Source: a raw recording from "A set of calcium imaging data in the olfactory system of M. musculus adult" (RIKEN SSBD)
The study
In vivo two-photon GCaMP imaging of the adult mouse olfactory system, from sensory neurons in the nose to mitral/tufted cells in the olfactory bulb. It compares activity during nasal airflow (natural breathing, artificial sniffing or continuous flow) and during odors at several dilutions.

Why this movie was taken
It is one of many trials, not chosen for what it shows. A living tracheotomized mouse receives valeraldehyde 1:100 (inferred from file label) for 12 s, with artificial sniffing, one cycle per 0.6 s (inferred). GCaMP3 (brighter when calcium rises) reports mitral/tufted cells, probably their dendrites in glomeruli (inferred). Stimulus times are not recorded; onset near 55 s is inferred from sampled trials of the series, so offset would be near 67 s. Both panels show the same 457 x 16 µm strip (0.66 µm per pixel). Top: fluorescence in gray. Bottom: dF/F against the mean of 48-53 s; black no change, red +30%, yellow +80%, white +150% or more, blue -25%, cyan -50%. 249 frames, 0.112 s apart, each averaging 4 scans, cover 48.0-75.8 s of an 81 s recording. The dF/F is blurred (4 µm); detector offset, motion and bleaching are not corrected, so shifts or drift can mimic signal.

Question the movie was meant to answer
Does mitral/tufted cell calcium change around the odor period under artificial sniffing, and if so where, when and in which direction?

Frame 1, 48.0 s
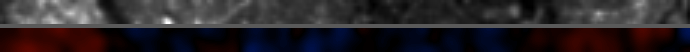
The strip crosses the olfactory bulb's input layer, where mitral and tufted cells probably spread their dendritic tufts inside glomeruli. Each glomerulus collects axons from sensory neurons sharing one odorant receptor. Those axons release glutamate onto the tufts, while periglomerular and other local interneurons restrain them, so an odor can raise calcium in some glomeruli and lower it in others. GCaMP3 reports that calcium with a lag of a few hundred milliseconds. Because the mouse is tracheotomized, its breathing no longer drives air through the nose; artificial sniffs do, about every 0.6 s. In other work, airflow alone can excite sensory neurons, many of which are mechanosensitive, so these cells may follow the sniff before any odor arrives. The experiment asks what valeraldehyde, an aldehyde, adds to that rhythm.

The bulb should now be in its pre-odor state, about 7 s before inferred onset. GCaMP3-rich neuropil at one end is set off by a dark gap, perhaps a vessel or glomerular border, and sits modestly above its own baseline average, as does a second patch near the opposite end. The neuropil between them is at or slightly below average. This could be one phase of sniff-driven activity or spontaneous fluctuation, but a single frame cannot separate these from tissue motion.

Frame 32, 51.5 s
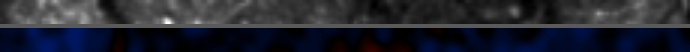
The mitral/tufted tufts already follow the artificial sniffs before any odor: their calcium rises and falls every 0.6 s throughout the labelled neuropil. The strongly labelled patch beside the dark gap swings by about 8-9% either side of its average and the patch near the opposite end by about 7%, whereas the central neuropil and the dim stretch before the opposite patch move by only 3-4%. The low state of both patches at 51.5 s is therefore one phase of this cycle rather than inhibition.

In other work, airflow alone excites sensory axons in about half of all glomeruli (reviewed in PMC13116878), so the rhythm is probably mechanosensory drive by clean air, relayed by glutamate release, although residual odor in the line is possible. The unequal swings fit separate glomeruli with different receptor input and local inhibition. The opposite patch also crests about 0.1 s before the central neuropil, and landmarks stay in place, neither of which a shared tissue pulsation predicts. Any odor response must exceed this rhythm.

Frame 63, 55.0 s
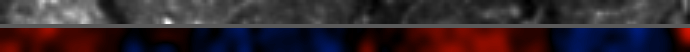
Mitral/tufted tufts in some glomeruli have abruptly raised their calcium, probably in answer to the first odor-laden sniff. Until 54.8 s every region keeps its 0.6 s rhythm, with the patch beside the dark gap swinging between about -9% and +9% and the central neuropil only slightly higher than before. By 55.0 s that patch is at +9% just when a trough is due. The dim stretch before the opposite patch reaches about +11%, up to +17% in its brightest part, well beyond its usual 3-4% swing, and a small structure at the extreme end rises by a similar amount.

The likely cause is valeraldehyde binding receptors on particular sensory neurons, whose axons release glamate onto these tufts. A rise at the wrong phase of the sniff cycle is hard to explain by the ordinary rhythm. The opposite patch and central neuropil are still at their ordinary trough, which argues against whole-field motion and is not evidence of odor-evoked inhibition. One frame cannot yet exclude a spontaneous burst.

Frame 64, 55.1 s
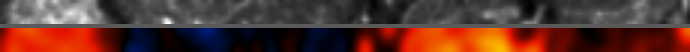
The mitral/tufted tufts are still in the steep rise of their response, probably because glutamate from odor-activated sensory axons keeps depolarizing them and calcium enters through NMDA receptors and voltage-gated channels. In a single 0.11 s frame, the patch beside the dark gap climbs from roughly +10-15% to +35-40%. The dim stretch before the opposite patch goes from about +20% to +45-70% and now brightens in the raw fluorescence too. This exceeds every pre-odor fluctuation noted, so a spontaneous wobble becomes less likely.

The simultaneous climb in separated patches suggests one shared drive, such as an odor-laden sniff reaching several receptor types. The opposite patch, slightly low a frame ago, now edges above average, so it may be joining late or weakly. The central neuropil stays near or slightly below average while landmarks hold still, which argues against motion. Uncorrected detector offset makes percentages in dim and bright tissue hard to compare.

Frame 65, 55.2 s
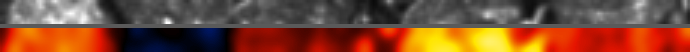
The mitral/tufted population is now recruiting later members, so the response is spreading to more of the neuropil. The opposite patch, barely above average a frame ago, climbs to about +25-35%, which shows that it was joining late. Half of the central neuropil, on the side away from the dark gap, also rises to roughly +15-20%. The early dim stretch continues from about +45-70% to +70-100%, while the patch beside the gap gains only about 10%, perhaps slowing.

In other work, glutamate input reaches different glomeruli with different latencies after an inhalation (PMC8059884), and interneurons may add delay. Either could explain this roughly 0.1 s lag, although out-of-focus light from strongly active neighbors may add to the faint central rise. The neuropil next to the gap stays about 3% below average, although its own sniff swell, which reached +8-10% in the last cycles before the odor, is due to be rising. That selectivity argues against a whole-field brightness change and hints that drive is weakened there, but one missed swell does not demonstrate inhibition.

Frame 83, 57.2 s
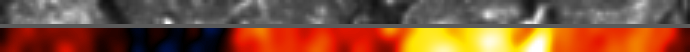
The mitral/tufted tufts are separating into sustained and fading responders while the odor is probably still flowing. Calcium beside the dark gap peaks near +50% at 55.7-55.8 s, then sinks to roughly +15% at 57.2 s, its raw fluorescence dimming too. The strongest stretch reaches about +100-150% by 55.8 s and has lost only about a tenth of that by 57.2 s. Receptor adaptation, weakening glutamate release or periglomerular inhibition could each explain the local fade; general bleaching would not spare the neighbors.

The 0.6 s rhythm continues on top of these trends and is larger where odor now drives the tufts: about 10-11% either side of the mean in the strongest stretch and the responding central half, against 3-4% before. That fits odor arriving in pulses with each sniff. The patch beside the gap crests first, followed by the strongest stretch, the opposite patch and, almost 0.2 s later, the central half, so its fall at 57.2 s while others crest is a lead in phase on top of its decline.

The responding central half reaches about +40-50% with a sharp border, so stray light from neighbors explains it less well. The other half hovers near or just below baseline with a somewhat smaller sniff ripple than before odor.

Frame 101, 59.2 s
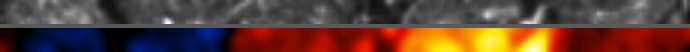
The mitral/tufted tufts beside the dark gap are losing their odor response while the rest of the responding neuropil largely holds its own. That patch swings with the sniff around a falling level: its crests drop from about +24% at 57.5 s to +14% at 58.2 s and +7% at 58.8 s, and its troughs reach -12% by 59.1 s. Elsewhere, the dimmer state at 59.2 s is a trough. At 58.8-58.9 s the central half still crests near +36%, while the strongest stretch and opposite patch have slipped only by about a tenth to a fifth from 57.1-57.2 s.

The fading patch crests about 0.1 s before the strongest stretch and opposite patch and almost 0.2 s before the central half, repeating the order of earlier sniffs. Glomeruli following each sniff with different delays explain this; a shared focus change would not keep that order.

The local fade probably reflects receptor adaptation or interneuron inhibition. The neuropil next to the gap averages about 3% below baseline, having been about 3% above it just before odor, and its sniff ripple is roughly halved. This hints at weak suppression, although slow drift could contribute.

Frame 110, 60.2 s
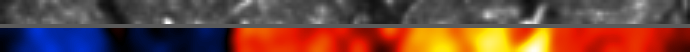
The mitral/tufted tufts follow the same sniffs with different delays, while the patch beside the dark gap goes from fading to below its pre-odor level. The strongest stretch, responding central half and opposite patch trough near 59.1-59.2 and 59.8-59.9 s and crest near 59.4-59.5 and 60.0-60.1 s, matching the 0.6 s cycle. Their rebounds, to about +36% in the central half, confirm that the 59.2 s dimness was a trough rather than lost response.

The fading patch crests first, at about -5% near 59.9 s while the others are still low, and is already sinking to about -16% by 60.2 s as the central half comes off its crest. With each region in its usual order, this is one rhythm with a lead of 0.1-0.2 s, not opposite behavior, and landmarks hold steady. Probably its input is brief and its mean level is being pulled down by adaptation or by inhibition, perhaps from periglomerular cells; slow drift remains possible.

The neuropil next to the gap stays about 4% below baseline with a small ripple and does not deepen, so any suppression there is weak.

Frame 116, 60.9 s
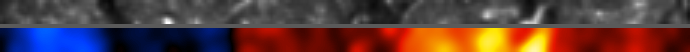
The mitral/tufted tufts pass through one full sniff-length cycle here, and their glomeruli follow it with staggered timing. The patch beside the dark gap is least suppressed first, about -11% near 60.4-60.6 s. The strongest stretch and opposite patch crest near 60.7 s, and the responding central half near 60.7-60.8 s. By 60.9 s all are falling or low. Different receptor input strengths or local inhibition could set such delays. A purely shared brightness or focus change would not produce the stagger.

The patch beside the gap also reaches about -25%, the lowest seen so far, while its sniff ripple has shrunk from about 9% to about 5% either side of its mean. Because its baseline was measured during sniffing, it may be losing ongoing airflow-driven activity to adaptation or periglomerular inhibition; drift alone would not shrink the ripple. The strongest stretch still holds about +50-90% at its trough, so odor drive there probably persists. The neuropil beside the gap barely changes.

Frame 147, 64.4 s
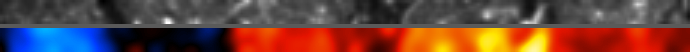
The mitral/tufted tufts now hold two opposite states while the odor probably continues: excitation that persists with a slow decline, and one patch whose calcium keeps falling. The patch beside the dark gap sinks smoothly, from about -24% at the 60.9 s trough to -32% on average and -35 to -40% at its core by 64.4 s, and its raw fluorescence dims. Its sniff ripple shrinks to about 2% either side of the mean, so the tufts are losing the pulse of each sniff as well as calcium.

Adaptation that removes sniff-driven input would do this, and so would sustained inhibition by periglomerular or other interneurons. In other work, suppressed calcium in these cells usually accompanies reduced glutamate input (PMC8059884), which favors lost drive without settling it here. The neuropil across the gap stays within a few percent of baseline, so field-wide bleaching is unlikely.

The strongest stretch keeps a full sniff ripple, but its crests fall from about +85% to +73% and its troughs from +60% to about +47%, so its input probably adapts slowly. The responding central half crests near +25-30% and dips to about +10% on every sniff, without new recruitment.

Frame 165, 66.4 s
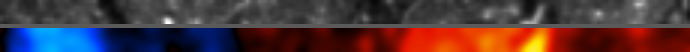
The mitral/tufted tufts still follow the sniff with a slowly weakening response, and none of them shows an abrupt loss of excitation before the inferred odor offset. The responding central half crests at about +28% at 64.9 s, +27% at 65.5 s and +20% at 66.0 s, dipping to about +7-13% between, so its low level at 66.4 s is mainly a trough. The strongest stretch and opposite patch dip at 65.7-65.8 s, rebound at 65.9-66.0 s and dip again at 66.3-66.4 s, as a 0.6 s cycle predicts.

The strongest stretch rebounds to about +60-85%, but its troughs reach about +35-50% over much of its area, continuing its slow decline. Weaker sensory input, as receptors adapt, or growing interneuron inhibition could let calcium drain further between sniffs.

The patch beside the dark gap levels off near -35 to -40% with a ripple of only about 1%, consistent with sustained suppression or lost airflow drive. The neighboring neuropil dips to about -6% at 66.4 s, the same trough it makes on every sniff, so no shared brightness or focus change is needed.

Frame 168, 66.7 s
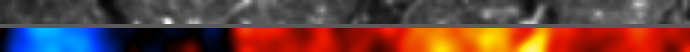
The mitral/tufted tufts take up calcium on another probable sniff, so odor drive has not yet visibly ended just before the inferred offset. The strongest stretch rises first, mostly by 66.6 s, then levels off near +50-80%. The responding central half hardly moves until 66.5 s, then climbs over two frames from about +7% to +24%, close to its recent crests. The opposite patch recovers to about +26%.

This 0.1 s lag repeats the order seen at onset and on the sniffs between, and fits weaker sensory input or interneuron delay in the central glomerulus. Because the lag recurs, it is probably a lasting property of these inputs rather than chance.

The patch beside the dark gap stays near -35 to -40%, so this sniff does not relieve its suppression or lost drive. The neighboring neuropil returns to baseline on its own small sniff ripple, while bright puncta near its edge stand out more than before, which may be local tissue movement.

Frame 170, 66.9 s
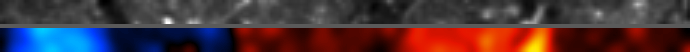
The mitral/tufted tufts are emptying of calcium between sniffs, and this trough alone cannot show whether the odor has ended. Over 0.2 s the strongest stretch falls from about +60% to +36% on average, the responding central half from +24% to about +11%, and the opposite patch from +26% to about +9%. A trough is due about now, 0.6 s after the one near 66.4 s, though the strongest stretch already lies slightly below its recent troughs of about +43%. Probably glutamate release pauses between odor pulses while pumps and exchangers clear calcium.

The fall is no faster than on earlier sniffs, when the strongest stretch also lost roughly 20% in two frames. The quiet neuropil beside the dark gap slips to about 5% below baseline, the level of its ordinary troughs, so the common dip needs no shared brightness or focus change.

The patch across the gap stays near -35 to -40%, so its suppression or lost drive has not lifted. A missing rebound near 67.2 s would be better evidence of odor offset.

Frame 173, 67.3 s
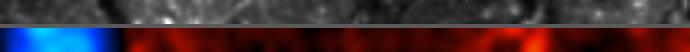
The mitral/tufted tufts miss their expected sniff rebound, so odor drive has probably ended, close to the inferred offset. A rise was due near 67.1-67.2 s, but the strongest stretch keeps draining: its broad, dim part falls from about +30% to below +10%, while its brightest core still holds about +30%. The responding central half and opposite patch stay only slightly raised. Without fresh odor-driven glutamate release, pumps and exchangers probably clear the remaining calcium.

The quiet neuropil beside the dark gap does the opposite. It jumps from about -5% to +10% by 67.2 s and +13% by 67.3 s, where its recent sniff crests reached only about +2%. The whole neuropil takes part up to its border with the central half, and its raw fluorescence brightens too while landmarks keep their place, so this is probably a real off-response on the first clean-air sniff rather than tissue shift. Release from odor-recruited interneuron inhibition, or returning airflow drive, could explain it and strengthens the hint of weak suppression there during odor.

The patch across the gap stays near -35 to -40%, so its suppression or lost drive outlasts the first missed sniff.

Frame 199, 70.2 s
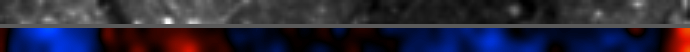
The mitral/tufted tufts have lost their odor-evoked excitation and some settle below their pre-odor level, which supports odor offset near 67 s. Last to empty is the brightest core of the strongest stretch, still about +9% at 67.7 s and negative by 68.2 s. The whole stretch then rests near -8 to -10% with almost no sniff ripple, although it rippled by about 3% before odor. The opposite patch also averages about -9% but still ripples by about 5%, and the responding central half ripples around baseline. A sniff rhythm lost in one region while neighbors keep theirs suggests that adapted receptors, or lingering interneuron inhibition, have removed its airflow drive; drift would not.

The long-suppressed patch across the gap begins to recover last, holding near -35 to -40% until about 68.7 s, then easing to about -16 to -20% by 70.2 s as its sniff ripple returns. Inhibition or adaptation outlasting the odor by almost 2 s would fit.

The neuropil beside the gap keeps a mean of about +7-10%, with its sniff ripple restored to about 4%, which supports an off-response; edge puncta exaggerate it locally. The extreme end also stays raised, but at a structure whose shape changes.

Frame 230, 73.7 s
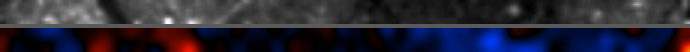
The mitral/tufted tufts in the long-suppressed patch across the gap regain most of their pre-odor calcium, and their sniff rhythm with it, over about 6 s after the inferred odor offset. Their crests climb from about -16% at 70.2 s to -2% at 72.0 s and +4% at 73.2 s, while the level averaged over a sniff rises from about -20% to -9% and then about -3%. The ripple regains roughly its pre-odor size, about 8% either side of the mean. Bleaching would not reverse, and drift would not restore a rhythm, so real suppression or lost airflow drive during the odor is now more convincing. Sensory receptors probably recover from adaptation, or interneuron inhibition wanes, letting sniff-driven input return.

The formerly strongest stretch does not recover alongside it, staying near -10% without a visible ripple. Lingering adaptation could do this; the deepest dip adjoins a bright punctum and may include slight tissue shift, but the rest of the stretch is evenly low. The central neuropil ripples by about 4% around baseline as before odor, and the neuropil beside the gap stays about 6-8% raised on average with a strong sniff ripple, prolonging its off-response.

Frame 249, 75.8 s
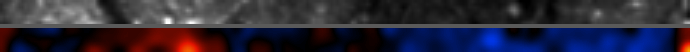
The mitral/tufted tufts have returned to following the sniff without an odor response, though not every glomerulus is back at its starting state. The patch across the gap now swings every 0.6 s between about -8 to -12% and +5 to +9%, much as before odor, and averages close to baseline. The slight dip at 73.7 s was part of this rhythm. The formerly responding central half crests about 0.1 s later, as it did before odor, and makes one larger swell, to about +11%, at 74.6 s; the two are delayed relative to each other, not opposed. Airflow-driven input with different delays fits this.

The formerly strongest stretch still sits near -10% with under 1% of sniff ripple, and the opposite patch averages about -8% but keeps rippling by about 5%, almost 9 s after inferred offset. The lost rhythm points to airflow drive still removed by lingering adaptation or inhibition in the first; drift or bleaching could add to the low level of both. The neuropil beside the gap keeps a mean of about +9% and a ripple slightly larger than before odor, so its raised state persists, although the edge puncta inflate it.

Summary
Mitral and tufted cells receive glutamate from sensory axons in glomeruli, where local interneurons restrain them. GCaMP3 reports the resulting calcium, probably in their dendritic tufts. Before odor (48.0-54.8 s), the neuropil already followed each 0.6 s sniff, by 3-9% either side of baseline. Near 55.0 s, calcium jumped in the patch beside the dark gap and in the eventual strongest stretch; by 55.2 s the opposite patch and half of the central neuropil had joined. Responses then diverged. The strongest stretch peaked at about +100-150% at 55.8 s and declined slowly, to crests near +60% at 66.7 s, with a strong sniff ripple. The patch beside the gap peaked at about +50% near 55.8 s, fell below baseline from about 59 s and reached -35 to -40% as its ripple vanished, probably through lost sniff-driven input or interneuron inhibition. The neuropil across the gap was at most weakly suppressed, then jumped to about +10% when the odor ended. Excitation drained after 66.7 s, without the rebound due at 67.2 s. The suppressed patch regained its level and rhythm by about 74 s, while the formerly strongest stretch stayed near -10% without rhythm.

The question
Yes, calcium changes around the odor period, in both directions. The increase is clear: it starts at 55.0-55.2 s in several separate regions, at the wrong phase for the ongoing rhythm, far exceeds it, spares the neuropil next to the gap and ends near 67 s. The decrease in the patch beside the gap is also convincing, because its sniff ripple shrinks from about 9% to 1% and both level and ripple return. The neuropil next to the gap shows an off-response near 67.2 s. Three repeat valeraldehyde trials of the same strip show the same rises, suppression and off-response, so chance or one-off movement is unlikely. Inhibition and loss of airflow-driven input remain indistinguishable. The raised structure at the extreme end after offset is uncertain, since it differs between trials. Stimulus times are inferred, and without an odor-free trial under the same sniffing, attribution to valeraldehyde is probable rather than proven.

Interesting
First, one patch switches from excitation to suppression that outlasts the inferred odor by almost 2 s before recovery begins, losing and regaining its sniff rhythm. This could mean strong receptor adaptation or delayed periglomerular inhibition. I am confident of the switch, but not of its cause; in other work, suppressed calcium in these cells usually accompanies reduced glutamate input (PMC8059884). Imaging sensory axon terminals alongside tufts, then blocking GABA receptors locally, would help separate these.

Second, the odor changes when regions fire within the sniff, not only how strongly. The patch beside the gap and the strongest stretch crest about 0.1 s earlier than with clean air, and the opposite patch about 0.05 s later, in this trial and the repeats. Glomeruli might thus carry odor information in timing. Confidence is moderate, because the shifts are near one frame although averaged over many cycles. Faster imaging with recorded sniff phase would test it.

Third, the formerly strongest stretch stays about 10% below baseline and loses its sniff rhythm for almost 9 s after offset, while neighbors keep theirs. Lingering receptor adaptation could abolish its airflow-driven input; glomerular habituation after long odor exposure has been traced mainly to the sensory periphery (PMC4585128). Confidence is moderate for lost drive, lower for the exact level, where drift or bleaching could contribute. Longer, motion-corrected recordings and a sensory-axon indicator would decide.

